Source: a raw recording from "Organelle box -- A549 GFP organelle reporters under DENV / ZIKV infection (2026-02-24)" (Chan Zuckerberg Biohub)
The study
Live A549 human lung adenocarcinoma cells, each well carrying one GFP-tagged organelle marker, were imaged in 3D every 6 h on a spinning-disk confocal, either uninfected (two wells) or infected with dengue or Zika virus. The aim of such a collection is to compare organelles across conditions.

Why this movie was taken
It is one of nine dengue fields with this marker, all from well C2; fields may overlap and are not independent replicates. It was not chosen for what it shows. Left panel: GFP-TOMM70, marking the mitochondrial outer membrane, as a maximum projection that may not span the whole cell depth (gamma 0.7, fixed contrast; brightest parts can saturate). Right panel: label-free phase of the same field, one plane. There are only 4 frames, at 0, 6, 12 and 18 h after the first; filming began a few hours after virus was added, exact delay and dose not given. Scale 0.352 µm per pixel, about 210 µm across each panel. No channel reports which cells are infected. Cells can move, divide or detach unseen between frames. Bleaching, drift and focus are uncorrected.

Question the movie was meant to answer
Do the mitochondrial network and the cells' number, shape and appearance change over 18 h in a dengue-exposed well, and if so how?

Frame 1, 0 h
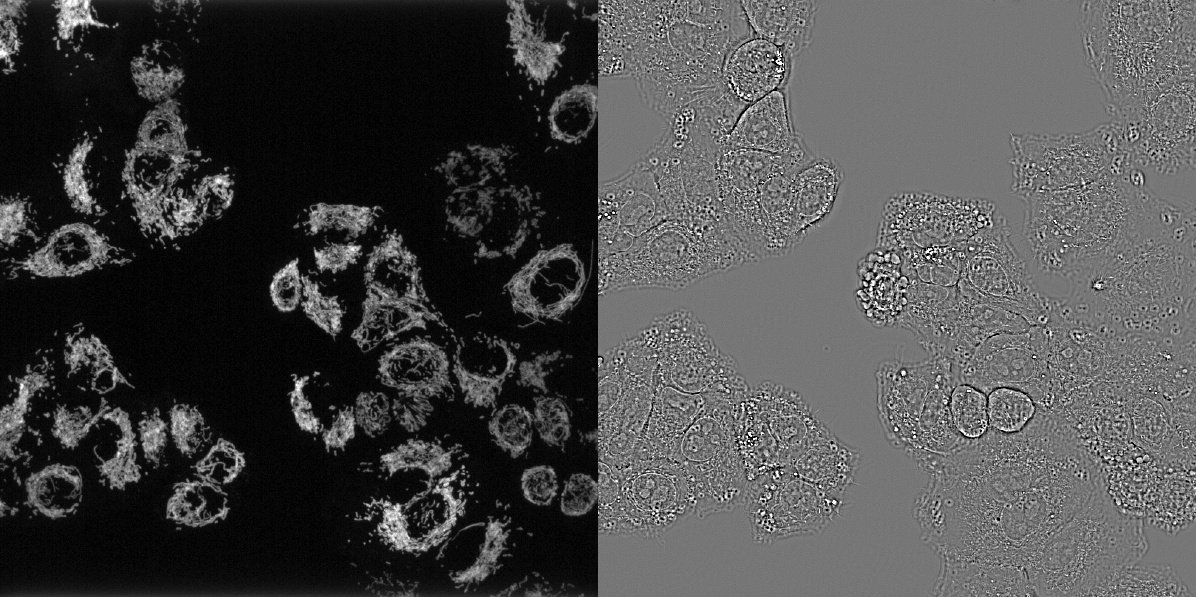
These A549 lung carcinoma cells grow as flat epithelial islands, and GFP-TOMM70, an import receptor of the mitochondrial outer membrane, outlines each cell's mitochondria. The network is normally remodelled by fusion (mitofusins, OPA1) and fission (Drp1), and is spread along microtubules around the nucleus. Dengue replicates on ER membranes that contact mitochondria. In other work it has been reported both to elongate mitochondria, by restraining Drp1, and to fragment them, by cleaving mitofusins; outer-membrane MAVS also relays RNA sensing, with TOMM70 as a partner. The movie tests whether either shape change, or cell loss, emerges over 18 h.

At this start, a few hours after virus addition, most cells look spread and attached, with mitochondria ringing dark nuclei. Network shape already varies: some cells hold long, looping tubules, while neighbours carry short rods, so any later shift must exceed this spread. Two rounded, abutting cells in the central island, each with a compact ball of short mitochondria, are probably new daughters, since fission accompanies mitosis. A cell at that island's edge is heavily blebbed, perhaps dying, yet a mitochondrial ring persists there. With infection unmarked and little time elapsed, neither it nor the variation can be assigned to dengue.

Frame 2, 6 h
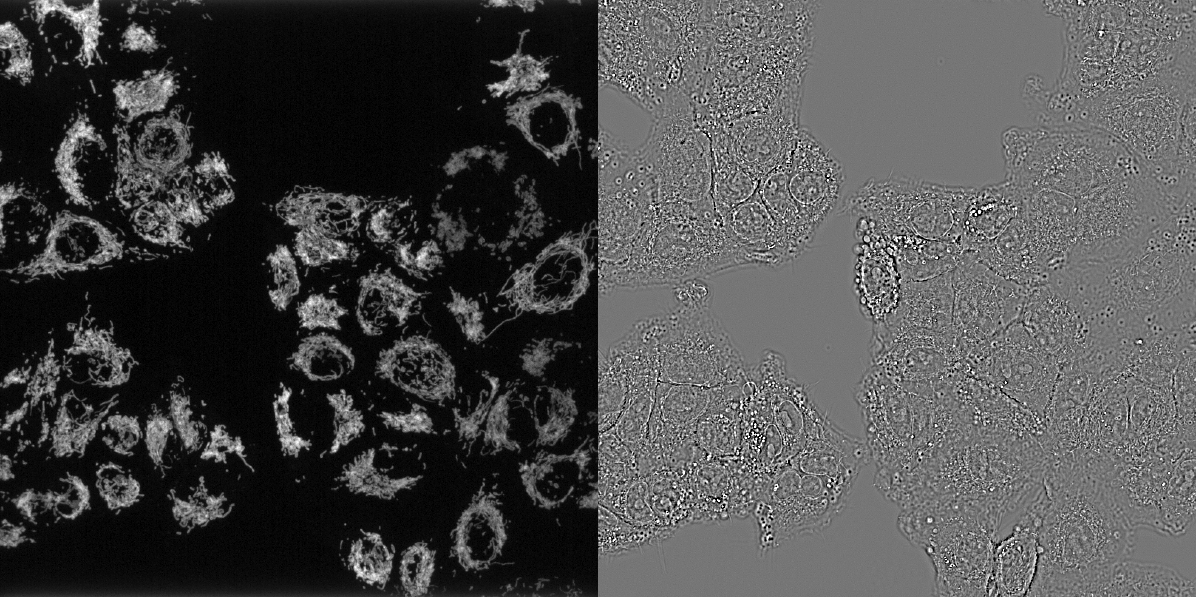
The cells spread into the gaps over these 6 h: coverage rises from about 69% to 77% of the field, and the three islands, separate at 0 h, now touch through thin margins. No clear loss is seen. The rounded pair in the central island is gone; flat cells with spread mitochondria occupy its place, supporting the post-division reading, since daughters normally re-adhere and rebuild their networks. A rounded cell in the upper-left island has also flattened or divided unseen. Near the bottom, a newly contracted cell and a neighbour hold compact, bright mitochondria close to where a single very bright cell lay at 0 h, so they are perhaps its daughters.

The blebbed edge cell has lengthened but keeps textured mitochondria, so the earlier suggestion that it was dying is weakened: it has neither detached nor lysed. Two vesicle-rich, compact cells present at the lower right at 0 h have given way to flatter cells, so that appearance too can be transient.

Mitochondria do not shift in one direction. A cell at the right has extended its looping tubules into longer peripheral strands, consistent with continued fusion and microtubule transport, while a central neighbour stays rich in short rods. The dim territory above them, apparently at least two adjoining cells, keeps the short, clumped mitochondria it had at 0 h. Dengue could contribute to either shape, but ordinary cell-to-cell variation fits equally well.

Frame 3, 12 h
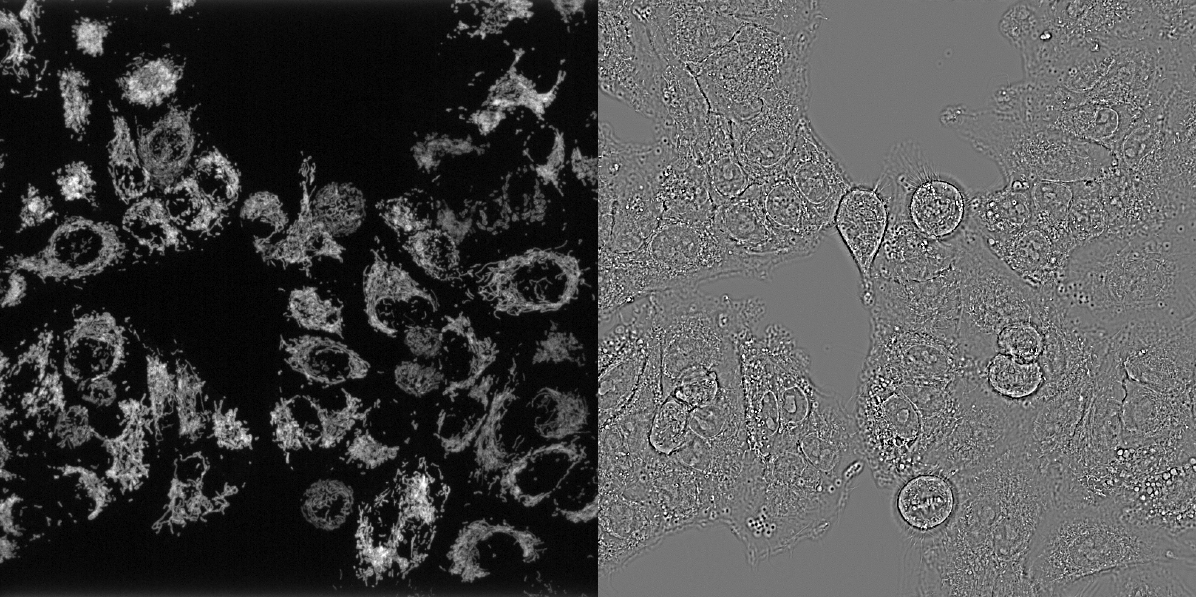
Division is the clearest activity at 12 h. A rounded cell near the bottom carries a bar across its middle in phase, probably a metaphase plate, and its mitochondria form a fine meshwork around a darker core. Another round cell tops the central island, tethered by thin fibres, presumably entering mitosis. Abutting rounded pairs within the central and lower-left islands look like new daughters, each having inherited mitochondria. TOMM70 is dim in most of these cells, perhaps because the projection misses part of their height rather than because protein is lost. Around them the sheet keeps closing, now covering about 84% of the field.

The contracted pair near the bottom has re-spread. The blebbed edge cell is probably now the smooth teardrop reaching the upper-left island, its tail ending where the blebbed cell stood. That further weakens the dying reading, though the 6 h gap leaves its identity uncertain.

Flat cells still range from long tubules to short rods, with no field-wide fragmentation or elongation. Round vesicles fill a lower-right cell again, as they filled two cells in that corner at 0 h but not at 6 h, so they come and go with whichever cells lie there rather than building up steadily. At least some cells here are still cycling, but their infection status is unknown.

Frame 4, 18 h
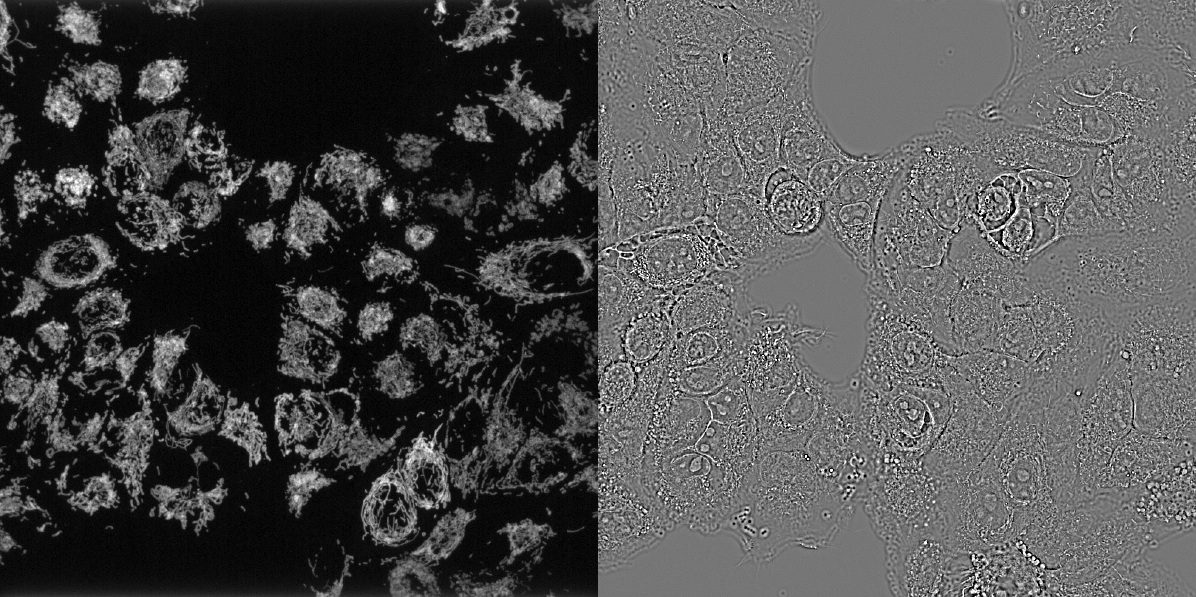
The rounded cells of 12 h have mostly completed or left division and re-spread. Flat cells now fill the sites of the central pair and the metaphase cell. Where the teardrop bridged the two upper islands, small flat cells with separate compact networks lie side by side, probably its daughters, which would mean it had rounded to divide. Islands already in contact have merged more broadly, and cells cover about 87% of the field. The mitochondria at the central pair's site have reopened into broader networks with brighter TOMM70, consistent with their earlier dimness coming from cell height rather than lost protein.

Rounding continues: a new round, coarse-textured cell in the upper-left island has a mitochondrial meshwork around a darker core and may be entering mitosis. A contracted pair lies in the upper central island, drawn back from its neighbours, one member with a bright mitochondrial clump, the other with a small ring. They could be daughters or stressed cells. A granular, retracted-looking cell at the bottom edge and a vesicle-rich cell at the lower right, where such cells were also present at 0 and 12 h, may be stressed, but neither can be tied to dengue.

More central cells hold compact mitochondria, plausibly from crowding, while two lower cells carry long perinuclear loops. Over 18 h, this field shows growth and mixed remodelling, without obvious mass cell loss or a uniform mitochondrial response.

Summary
Mitochondria form a network balanced between fusion and fission, spread along microtubules in flat cells and packed compactly when cells round to divide. GFP-TOMM70 reports the outer membrane, not respiration or infection. At 0 h, A549 cells formed three separate islands with networks ranging from short rods to long loops. By 6 h the islands already touched, a rounded pair, probably new daughters, had been replaced by flat cells, and a contracted pair had appeared near the bottom. At 12 h, several cells were rounded; one carried a probable metaphase plate, with fine, dim mitochondria around it. By 18 h, most of those sites held flat cells with reopened networks, while another cell had rounded up. The blebbed edge cell kept its mitochondria through 6 h and may be the smooth teardrop at 12 h, whose site held small flat cells at 18 h. At 18 h, many central cells were compact while two lower cells held long loops. The cells thus remained adherent, and at least some kept cycling.

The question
Partly answered. Coverage rises from about 69% to 77, 84 and 87% of the field, and mitochondrial territories counted by eye rise from roughly 45 to 65, with no obvious mass detachment. Three uninfected fields fill similarly (66-75% to 89-94%), so growth here is not clearly slowed. Shape changes are mostly rounding and re-spreading, with a few granular or contracted, possibly stressed cells at 18 h; blebbed cells also occur in an uninfected field. Mitochondria change within cells, but all four frames mix rods and tubules. Tubule ends per length of network, which separate looped from fragmented cells, barely move (median 0.25 to 0.26 per µm) and match the uninfected fields, so no uniform fragmentation or elongation is detectable. Bright round spots in phase are more numerous at 18 h in three dengue fields than in three uninfected ones, but earlier ranges overlap and all dengue fields come from one well, so this is only a lead. Whether dengue contributes is not answered: infection is unmarked, and 18 h may precede late effects; impaired mitochondrial fusion was shown in A549 cells 24 h after dengue infection [PMC4696832].

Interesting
1. The right-hand cell with looping tubules is probably the same cell in all four frames. Its network widens and no division is seen. An 18 h window may simply be shorter than its cycle, and a looped cell at the left edge of the upper-left island also seems not to divide, so arrest with sustained fusion is only one possibility. Moderate confidence in identity, low in cause. Test: image every 10 min with a FUCCI cell-cycle reporter, then stain for dengue NS3.

2. The two looped cells at 18 h may descend from one very bright cell at 0 h, via the contracted pair at 6 h and the bright adjacent networks at 12 h. Their shared brightness supports kinship. If so, sisters went together from compact, to short and scattered, to long loops, perhaps through inherited content, synchronous cycling or a common infection. Low to moderate confidence, because lineage is unseen. Test: track sisters and compare network length with unrelated neighbours, in infected and uninfected wells.

3. A dim territory above the looping cell, apparently at least two adjoining cells, has short, clumped mitochondria from 0 h through 12 h and remains dim at 18 h. Its presence in the first frame favours low reporter expression or a pre-existing state over a change during filming. Dimness is fairly certain; cause and cell continuity are not. Test: stain endogenous TOMM20, membrane potential and viral RNA together.

